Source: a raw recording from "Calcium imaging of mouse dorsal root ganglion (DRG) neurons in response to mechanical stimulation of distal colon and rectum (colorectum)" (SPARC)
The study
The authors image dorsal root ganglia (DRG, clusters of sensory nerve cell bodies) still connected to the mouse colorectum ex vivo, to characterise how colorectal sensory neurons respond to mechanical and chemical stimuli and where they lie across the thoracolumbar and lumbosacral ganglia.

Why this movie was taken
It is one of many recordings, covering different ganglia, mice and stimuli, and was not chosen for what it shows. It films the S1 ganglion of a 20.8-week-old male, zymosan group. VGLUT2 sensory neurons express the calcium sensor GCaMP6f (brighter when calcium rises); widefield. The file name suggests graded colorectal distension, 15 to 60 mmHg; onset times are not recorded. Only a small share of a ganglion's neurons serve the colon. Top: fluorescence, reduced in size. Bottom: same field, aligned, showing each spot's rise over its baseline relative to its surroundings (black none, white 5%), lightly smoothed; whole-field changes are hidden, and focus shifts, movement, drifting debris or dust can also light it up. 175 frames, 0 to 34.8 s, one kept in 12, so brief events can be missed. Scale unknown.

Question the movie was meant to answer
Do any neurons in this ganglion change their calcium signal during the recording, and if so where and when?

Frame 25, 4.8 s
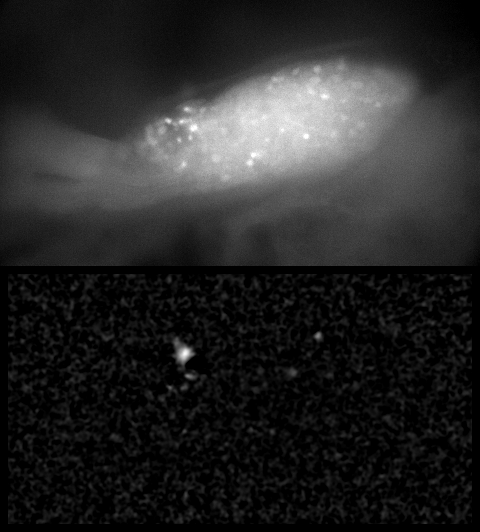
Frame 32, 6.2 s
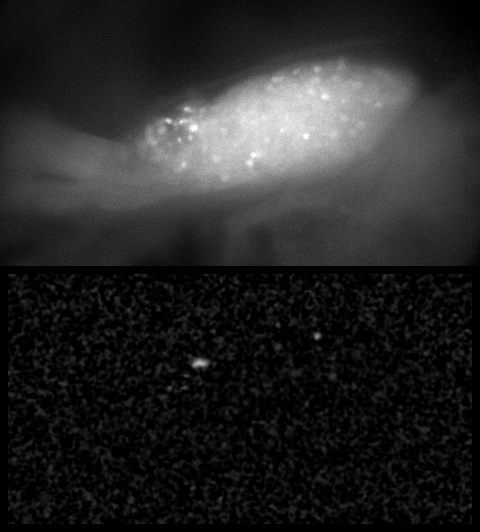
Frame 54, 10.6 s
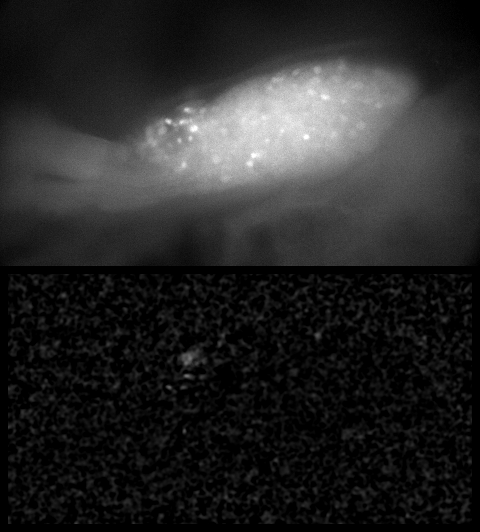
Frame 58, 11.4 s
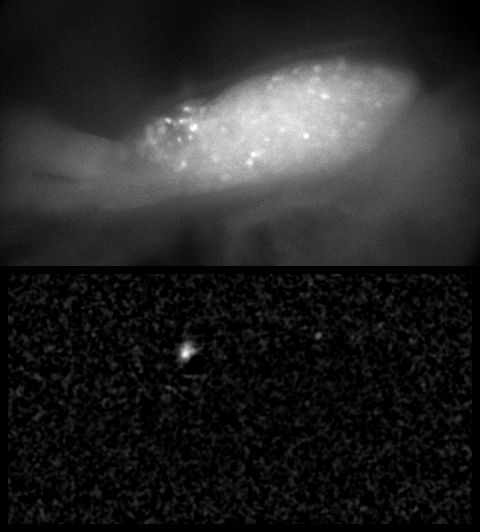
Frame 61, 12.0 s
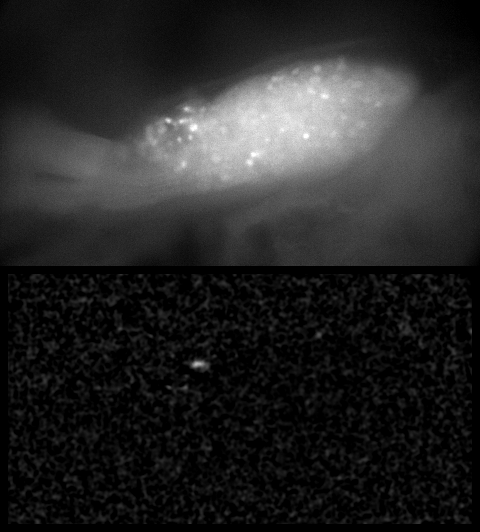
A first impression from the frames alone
One marginal site brightens repeatedly, with graded amplitudes. Seen: the same small site rises near 1.8, 5.7, 15.6, 18.4 and 29.2 s. The notes put the peak near 7% at 15.6 s, about 4% at 29.2 s and 2-3% for the weaker ones. Each rise fades in place within about a second. The 15.6 s event is preceded by a faint blur at 14.8-15.0 s, as if the signal built up. Established: somatic GCaMP6f rises quickly and decays over about a second after spikes, and amplitude grows with spike number. Inference: one sensory neuron fires single spikes or short bursts, probably spontaneously or with irregular mechanical drive. Its soma is not resolved, so it may be dim at rest or deep. It is the strongest calcium candidate in the movie.

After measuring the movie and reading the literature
One sensory neuron flickers irregularly in two recordings
A single small spot at the edge of one mouse sensory ganglion brightens like a firing nerve cell five times in 35 seconds, once before the gut was apparently stretched, and the same spot fires harder at different times in a second recording, so its link to stretching is unclear.

The cause of this flicker is untested: there is no pressure log, nerve block or proof that the cell serves the colon, and the stimulus-locking tests disagree between the two distension recordings.

What is seen is solid. A firing sensory neuron carrying GCaMP6f shows as a fixed, cell-sized spot that brightens and fades within about a second. At the lower margin of the tapered end of this S1 ganglion, one site does this. All 5 of 5 events named by the first reader exceed the 99th percentile of maxima at 1000 matched sites; four fainter rises do not, and I drop them. The largest reaches 6.8% over a frame noise of 0.59%. The centre stays within about a pixel, the spot is slightly narrower than resting somata, and neighbours stay quiet. The two strongest events fade with time constants near 0.5-0.6 s, plausible beside the published 1.3 s single-spike duration. The weaker three are broader, so single spikes are not shown.

Processing is unlikely to have made it. I used the fluorescence panel, reduced in size but not averaged in time; registration by interpolation cannot make one isolated spot rise. Keeping one frame in 12 can blur event shapes and hide brief events, not invent recurrent, multi-frame ones. The 29.2 s event follows a tissue jump, yet none of 1000 sites rises comparably. The same coordinates flare strongly in 1 of 3 other movies of this ganglion, at another focal plane and other times, and weakly in the two shear movies.

What drives it is inference. Ganglion jumps fit the published four 5-s pressure steps. Taking those as stimuli, 1 of 5 events precedes all steps, 3 fall inside, none in the fourth, and 1 begins 0.2 s after the last release. Contrast across steps is at chance. Against ongoing firing, the second recording is quiet before stretching and active mainly around the third and fourth steps, a contrast reached by only 0.6% of shifts, although I chose that window afterwards; activity also fills the gap and returns after the last step. A variable high-threshold afferent is therefore a serious rival. Gut contraction is too, since the 2021 bath recipe lists no nifedipine.

The source paper covers evoked responses in younger mice; searches for spontaneous activity or zymosan returned nothing. The nearest known work, PMC11017743, already shows spontaneous transients in DRG neurons in vivo, including in saline controls. What remains is one cell in one animal: an ordinary, well-repeated signal whose drive is open.

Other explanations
1. High-threshold colorectal afferent with delayed, outlasting and variable discharge (about 30%). For: Lyr2_2d steps 3-4 contrast; S1 has high-threshold afferents. Against: one event before steps, none in the fourth step of the main movie, activity in the Lyr2_2d gap and at 31.8 and 32.8 s after the last step.
2. Colorectal afferent driven by spontaneous gut contractions (about 15%; overlaps with ongoing activity). For: the 2021 paper's Krebs recipe lists no nifedipine, whereas the 2019 one does, so contractions may have been free; irregular motion waves occur in a shear movie. Against: no significant rhythm (autocorrelation 0.20 at 3.4 s, null 99th percentile 0.42). Contraction was not recorded. This reverses the weight I first gave nifedipine.
3. Registration, focus or movement artefact (about 3%). Against: neighbours quiet, shift correlations weak, jump test passed, repeat in another focal plane.
4. Drifting debris or dust (about 2%). Against: fixed centre, fading in place, same coordinates in another movie.
5. Axon or non-neuronal source rather than soma (about 10%). For: no clear resting soma, fibre-rich end, faint tail in the Lyr2_2d difference image. Against: soma-like size, VGLUT2-restricted sensor.
6. Dissection-injured neuron: not excluded; a possible cause of ongoing firing.

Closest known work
Nearest: PMC11017743 (opened, passages): spontaneous calcium transients in single DRG neurons in inflammatory pain, silenced by lidocaine, and also present in 7.9% of neurons in saline controls of the arthritis model. Same: ongoing activity seen by GCaMP in an intact DRG. Differs: in vivo, GCaMP6s, L4, paw or joint. Left as new: only one possible case in an ex vivo S1 ganglion attached to colorectum, without a nerve block.
PMC7991386 (opened, passages): same group and indicator, single-spike duration 1.31 +/- 0.19 s, four 5-s steps; evoked responses only.
PMC6513768 (opened, passages): S1 low- and high-threshold colorectal afferents ex vivo, classified by evoked response; the passages I read do not describe ongoing activity.
PMC3791392 (opened, passages): stretch sustains calcium discharge in rectal afferent endings, none in slack colon; differs in site and dye, and speaks against firing without stretch.

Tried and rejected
Rhythmicity: autocorrelation below null. General step-locking: absent in 2 of 2 distension movies over all steps (41% and 43% of shifts), but present in 1 of 2 when only steps 3-4 are used, a post hoc window. Lyr1_2d and Lyr2_2d as simultaneous planes of one trial: rejected, as zero-lag correlation is -0.26 and movement ranges differ, 3.3 against 1.5 px. Quantal amplitudes: not testable at 5 frames/s with five events. Co-activation with a flickering site near (272,165): 0.26, -0.12, -0.03, 0.08 in 4 movies, so no synchrony claimed. Dropped: four sub-threshold rises and the nifedipine argument.

